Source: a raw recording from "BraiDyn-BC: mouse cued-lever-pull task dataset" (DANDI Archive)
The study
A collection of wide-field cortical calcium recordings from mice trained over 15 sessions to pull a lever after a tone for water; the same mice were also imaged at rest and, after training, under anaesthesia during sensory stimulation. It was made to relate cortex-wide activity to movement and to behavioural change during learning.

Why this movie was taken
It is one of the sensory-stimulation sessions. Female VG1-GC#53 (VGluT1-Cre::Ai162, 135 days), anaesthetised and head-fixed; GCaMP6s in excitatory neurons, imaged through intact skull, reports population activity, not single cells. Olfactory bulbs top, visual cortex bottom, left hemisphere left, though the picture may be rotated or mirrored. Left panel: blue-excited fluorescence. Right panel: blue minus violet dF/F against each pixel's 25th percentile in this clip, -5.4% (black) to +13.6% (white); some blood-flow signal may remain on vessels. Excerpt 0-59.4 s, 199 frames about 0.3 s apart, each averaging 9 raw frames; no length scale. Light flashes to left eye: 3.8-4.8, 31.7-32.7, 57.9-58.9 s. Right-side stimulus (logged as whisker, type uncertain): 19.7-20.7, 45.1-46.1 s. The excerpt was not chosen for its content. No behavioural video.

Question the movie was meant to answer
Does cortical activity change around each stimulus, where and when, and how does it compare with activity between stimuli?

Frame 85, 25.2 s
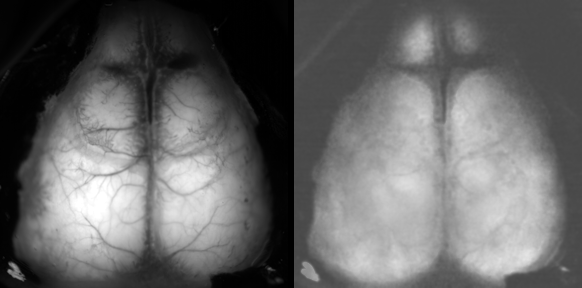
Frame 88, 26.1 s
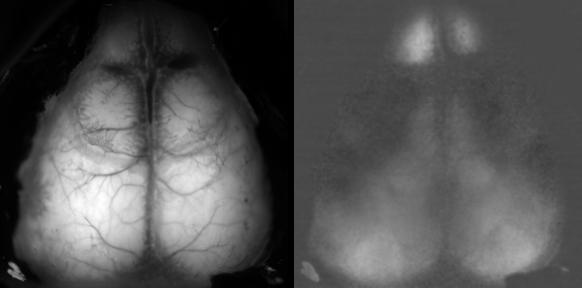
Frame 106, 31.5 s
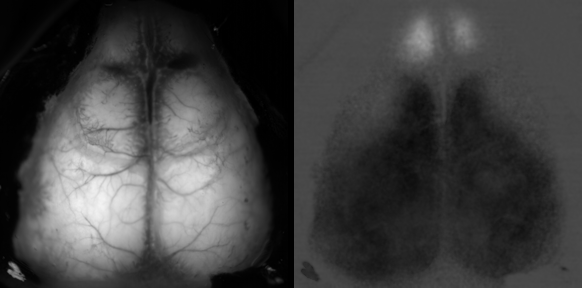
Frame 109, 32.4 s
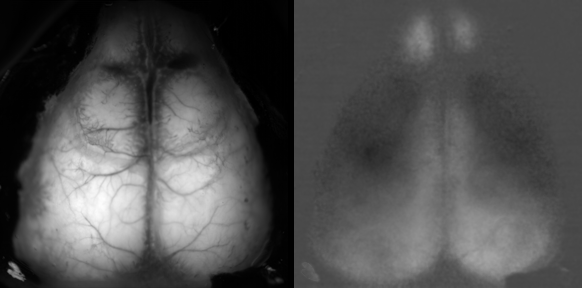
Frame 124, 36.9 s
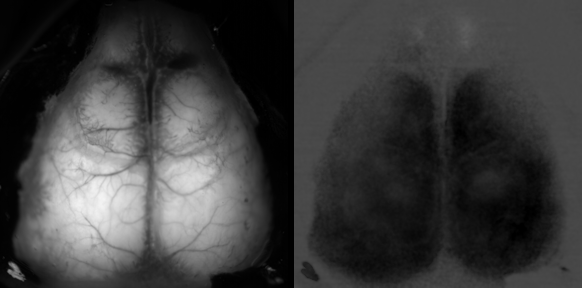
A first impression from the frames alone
Frontal and visual cortex fire together over a quiet parietal cortex mainly when the olfactory bulbs are raised. Frames: anterolateral and visual cortex are both active while parietal or midline cortex is quieter at 23.7, 33.9 and 59.4 s, when the bulbs are bright or still fading. At 57.6 s the same pairing appears as the bulbs start to rise. In anterolateral events with low bulbs (3.0-3.3, 9.3, 38.4, 44.1, 54.3 s), visual cortex is dark or low. The notes treat the bulbs as independent of the cortex. Inference: a slow shared state, perhaps basal forebrain, arousal or breathing drive, may change which areas join a wave even though the bulbs do not follow each wave. Two of the paired events follow flashes and the sample is small, so chance or light could explain part of it.

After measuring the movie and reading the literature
Frontal–visual pairing, weakly tied to olfactory bulb brightness
In one anaesthetised mouse the front-side and visual parts of the cortex lit up strongly together over a quieter middle three times in a minute, each time with the olfactory bulbs raised, but two of the three were next to light flashes and five other recordings did not show a clear link to the bulbs.

In this minute of anaesthetised cortex, 21 anterolateral waves pass in 59 seconds. The first reader saw frontal-side and visual cortex sometimes glowing together over a quieter parietal and midline cortex, mainly with bright olfactory bulbs.

The tests the claim most needs came out against it or could not be run. Pairing and bulb level are uncorrelated frame by frame (r = 0.13, p = 0.36; without flash windows r = 0.05, p = 0.80), and across 14 unstimulated waves no measure is significant. Breathing, pupil and the full recording are unavailable.

What is seen is still definite. Strong pairing occurs three times, at 23.7–24.0, 33.3–34.2 and 57.6–58.5 s, with raised bulbs in 3 of 3. But only 3 of 7 waves with raised bulbs are paired, against 0 of 14 otherwise; outside stimulus windows it is 1 of 4 against 0 of 10, p = 0.29. The bulbs rise in just two slow bouts, so a chance match is easy: p runs from 0.025 to 0.146 with the cut-off.

Processing is unlikely to have made the cortical pattern. It survives other baselines, region sizes and removal of indicator decay, is barely clipped, and has little implied blood-flow signal. Averaging nine raw frames blurs order below 0.3 s, so simultaneity is only that fine. The 59-second excerpt, however, can easily produce an apparent link with a slow bulb signal, whose own origin is unsettled.

Some evidence goes against my sceptical reading. With parietal and retrosplenial signal removed, frontal–visual correlation is +0.61 with raised bulbs and −0.41 otherwise; corrected over six cut-offs p = 0.020, though 0.075 without flash windows. Low-bulb examples, such as 6.9–7.2 s after the first flash, are weaker, one-sided and fade after decay removal. One awake mouse shows a same-sign trend (p = 0.08–0.20). Yet with the three episodes removed the high-bulb coupling is −0.07, so it consists of those events. No opened movie, 0 of 5, shows a significant link, and the same mouse awake has a strong pairing at low bulb.

I judge ordinary slow waves plus flash responses, coinciding with two bulb rises, most likely; that it is chance is inferred, and any cause is untested. Nearest known is Shimaoka and colleagues (PMC5401891): wave motifs whose incidence changes with anaesthetic level, without the bulb. Only the bulb link would be new, in one mouse and one minute, and it is not established. The source paper reports evoked maps here and, in an awake session, bulb and visual traces following the pupil.

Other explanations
1. A slow shared state changes wave routing, with the bulb as marker (about 15%). For: with parietal and retrosplenial signal regressed out, anterolateral–visual correlation is +0.61 at bulb >1.4% and −0.41 below (p = 0.01; flash windows out p = 0.03); corrected over six cut-offs p = 0.020, but 0.075 without flash windows; dropping any one episode leaves p = 0.01–0.02. Against: post hoc; with all three episodes dropped, high-bulb correlation is −0.07 against −0.42 (p = 0.07), so the positive coupling is those episodes; two bulb bouts; no effect in four other movies (p 0.19–0.97) and only a trend in the fifth.
2. Flash responses alone (about 8%). For: timing of 33.3 s, right-sided growth at 58.2–58.5 s. Against: 23.7 s is unstimulated; 57.6 s starts before the flash.
3. Blood flow, display or processing (about 2% for the cortical pattern, not excluded for the bulb rise). Against: checks.
Basal forebrain, arousal or breathing as cause: untestable here.

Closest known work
PMC5401891 (Shimaoka 2017, opened in part), the nearest: voltage imaging in mice recovering from pentobarbital; global waves fall into conserved motifs, including somatosensory/primary motor to visual and visual plus secondary motor to primary motor, whose incidence changes with anaesthetic level. Same: a few wave routes weighted by brain state. Differs: voltage indicator, minutes-scale state, no olfactory bulb. Left as new: only the possible link to bulb level, which is not established here.
PMC3778317 (opened in part): diagonal-band stimulation raises bulb principal-cell firing for 2–35 s in anaesthetised mice. Same: time scale of bulb rise. Differs: stimulated, no cortical waves.
PMC6829116 (opened in part): human fMRI; cites Matsui 2016 (not opened) for coactivations within global waves in mice. Differs: species, method, no bulb.
PMC12307678 (source, opened in part): OB and VISp follow the pupil awake.
No paper on bulb level predicting frontal–visual pairing surfaced in ten searches of open titles and abstracts.

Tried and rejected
Wave classification, lags, framewise regression with circular shifts; phase-randomised surrogates: signed index p = 0.36 all, 0.74 without flashes; positive part p = 0.08 and 0.02, the last favouring the link, but it is one of many tests and rests on few episodes. Spatial templates: the 33.9 s map correlates 0.71 with 6.9 s and 0.64 with 9.6 s at low bulb, but also 0.67 and 0.76 with the high-bulb episodes. ROI variants and z-scoring (weak z-scored crossings, maximum 0.4 at low bulb against 1.2–1.8 in the three). Hemispheres, leave-one-out; violet reconstruction; deconvolution, baselines, clipping, cut-off correction; five other movies. Several tests, no overall correction. ROIs in other mice were placed by hand, so those negatives are limited.

